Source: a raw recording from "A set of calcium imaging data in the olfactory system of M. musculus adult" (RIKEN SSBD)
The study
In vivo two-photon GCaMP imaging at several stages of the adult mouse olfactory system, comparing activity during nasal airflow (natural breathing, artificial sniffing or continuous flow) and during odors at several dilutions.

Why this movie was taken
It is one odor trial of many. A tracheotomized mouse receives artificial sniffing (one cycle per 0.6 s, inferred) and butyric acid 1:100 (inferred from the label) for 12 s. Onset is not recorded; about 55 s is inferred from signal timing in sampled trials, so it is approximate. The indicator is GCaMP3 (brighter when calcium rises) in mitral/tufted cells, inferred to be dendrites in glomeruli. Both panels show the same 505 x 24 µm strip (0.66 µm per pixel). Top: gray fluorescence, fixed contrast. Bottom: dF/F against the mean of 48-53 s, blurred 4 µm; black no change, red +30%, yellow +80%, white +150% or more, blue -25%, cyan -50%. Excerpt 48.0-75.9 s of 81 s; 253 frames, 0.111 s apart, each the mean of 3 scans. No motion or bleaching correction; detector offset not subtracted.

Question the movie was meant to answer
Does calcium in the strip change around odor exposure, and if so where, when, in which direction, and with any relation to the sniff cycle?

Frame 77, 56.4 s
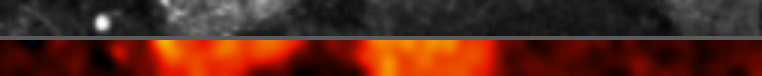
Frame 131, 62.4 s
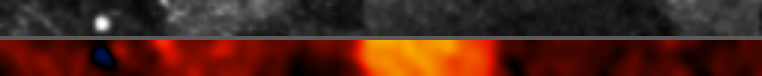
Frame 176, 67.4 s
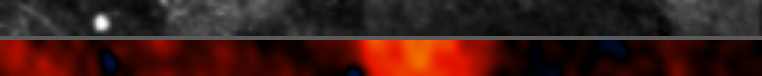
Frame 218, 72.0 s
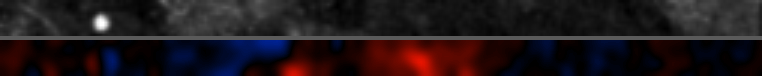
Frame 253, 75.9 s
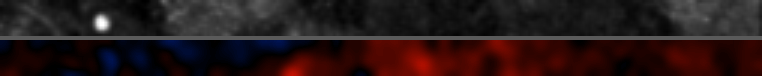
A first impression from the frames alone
Near glomerulus gains calcium as the odor ends, after having lost much of its odor response. While the central tufts miss their pulse and collapse, the near glomerulus rises to about 30% at 67.7 s, above its last odor pulses (notes), and its middle and near edge are still raised at 68.7 s. The far glomerulus and bright body do not share this, so focus is a poor explanation. Inference: release from lateral or presynaptic inhibition driven by the central group, or a glomerulus that prefers the lower concentrations passed during clearance. The second would also explain its early peak and later loss at full concentration.

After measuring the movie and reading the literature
Odor's end briefly brightens a fiber and one glomerulus
When a 12-second odor ends, most of the imaged strip of mouse olfactory bulb dims, but a fiber with its surroundings brightens for about a second in four of four trials, and the core of a nearby glomerulus gives one enlarged sniff pulse that is clear in two trials and weak in the other two.

No blank valve, other dilution, other duration or blocker trial exists here, so what causes this is untested. What is seen is a change at odor end in one field of view, in four trials of one odor.

When butyric acid is withdrawn, the central glomerulus loses its sniff pulse and the dim right field falls. Left of the bright body, an oblique fiber and the field around it do the opposite: 0.23 at 67.7 s after a late-odor maximum of 0.13, back to 0.07 by 69.0 s. The rise spans two sniff cycles and exceeds every earlier two-cycle rise tested in 4 of 4 trials. The first reader missed it.

The reader's own claim, about the glomerulus nearer the bright body, is right in this movie but narrower than stated. Its core gives one enlarged pulse, 0.34 after 0.20-0.25. Averaged over whole sniffs, the offset cycle is the highest of the last ten in 4 of 4 trials, but the step stands out from ordinary fluctuation in only 2 of 4. The right part of the glomerulus falls in 3 of 4.

Imaging artefacts are unlikely. Averaging three scans leaves few samples per sniff and could exaggerate a single peak, which is why cycle means are used. Smoothing, baseline choice and excerpting would not raise two places while others fall, and the gray panel shows the same map. The body barely moves.

On mechanism I lean to release from inhibition, about 40%. The fiber field follows the central group by about 0.3 s, is lowest when that group peaks, and its climb is uninterrupted when the central pulse goes missing. Against this, delayed excitation gives the same antiphase, the slope does not follow the central level, and neither site drops below its pre-odor minimum during odor. A preference for lower concentration fits the core, which is already strong on the first weak sniff, but not the fiber, which is nearly silent then. The two sites may differ. A valve transient is possible but has no counterpart at onset.

Off responses of mitral/tufted glomeruli are in print: 28 of 500 measurements had on and off responses (PMC8474650), and off cells and rebound occur around glomeruli (PMC3578271). The source paper could not be read. What is left as new is the within-sniff timing and the fiber: a repeatable new case of a known kind.

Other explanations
1. Glomerulus preferring the lower concentration passed during clearance, about 28%. FOR: in 4 of 4 trials the near core already gives 0.27-0.50 on the first sniff, when central is only about 0.3; rise-then-fall concentration curves are common (PMC11908152). AGAINST: the fiber field, with the clearest off event, shows only 0.02-0.03 on that first sniff in 4 of 4. Clearance is slower than onset, so this is not decisive. It may hold for the core alone.
2. Intrinsic or interneuron off/rebound response, about 15%. Known around glomeruli (PMC3578271). The fiber's cell type is unknown.
3. Valve, pressure or airflow change at odor end, about 10%. AGAINST: no matching fiber transient at odor onset, the far and dim right fields do not rise. A blank trial is missing.
4. Motion, focus, scatter or display, about 3%. AGAINST: body shift at most 0.22 enlarged px, central signal falling, gray panel shows it too, 4 of 4 repeats.
5. Other, including cortical feedback, about 4%.

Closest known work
Nearest: PMC8474650 (opened). Two-photon mitral/tufted glomeruli: 28/500 measurements had on and off responses, 2/500 off only, complex dynamics not seen in the input. Same: on+off output glomeruli. Left as new: within-sniff timing of the off event at a fixed sniff rate, restriction to part of one glomerulus, and the fiber field.
PMC3578271 (opened): off cells 3% of responding juxtaglomerular cells, 2% of responding glomerular regions; rebound firing in 4/7 inhibited cells. Differs: mostly interneuron somata, synthetic dyes.
PMC11908152 (opened): non-monotonic concentration responses ascribed to intra- and interglomerular inhibition; no offset result found by keyword.
PMC12236928 (opened): early-activated glomeruli suppress later mitral/tufted responses; no offset result in passages seen.
PMC8127944 (opened): analysis window includes 1 s after the plume because of rebound in tufted cells.
PMC3610170 (opened): apparent offset responses from sniff bursts in awake mice.
PMC4219419, PMC8059884, PMC4672005, PMC7335155 (opened, keyword passages only): no matching off response seen.

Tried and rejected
Focus or drift: shift at most 0.22 enlarged px, 4 of 4. Scatter from the central group: opposite sign. Duplicate trials: noise correlations -0.06 to 0.05. Averaging: three scans per frame leave about 5.4 samples per sniff, so single peaks are unreliable; with cycle means the fiber survives in 4 of 4 and the core step in only 2 of 4. Template excess: outside its null at the core in 4 of 4, but that null is biased low by the declining response, so I no longer lean on it. Peak-to-peak jumps of the fiber: not exceptional in any trial (1-5 of 13 as large), because the rise spans two cycles and the window just before already contains part of it. Whole near glomerulus rising: not supported; the right part falls in 3 of 4 and rises in trial 7. Low-concentration transient of the fiber at onset: looked for, absent. Search on external tufted cell rebound: quota used up.

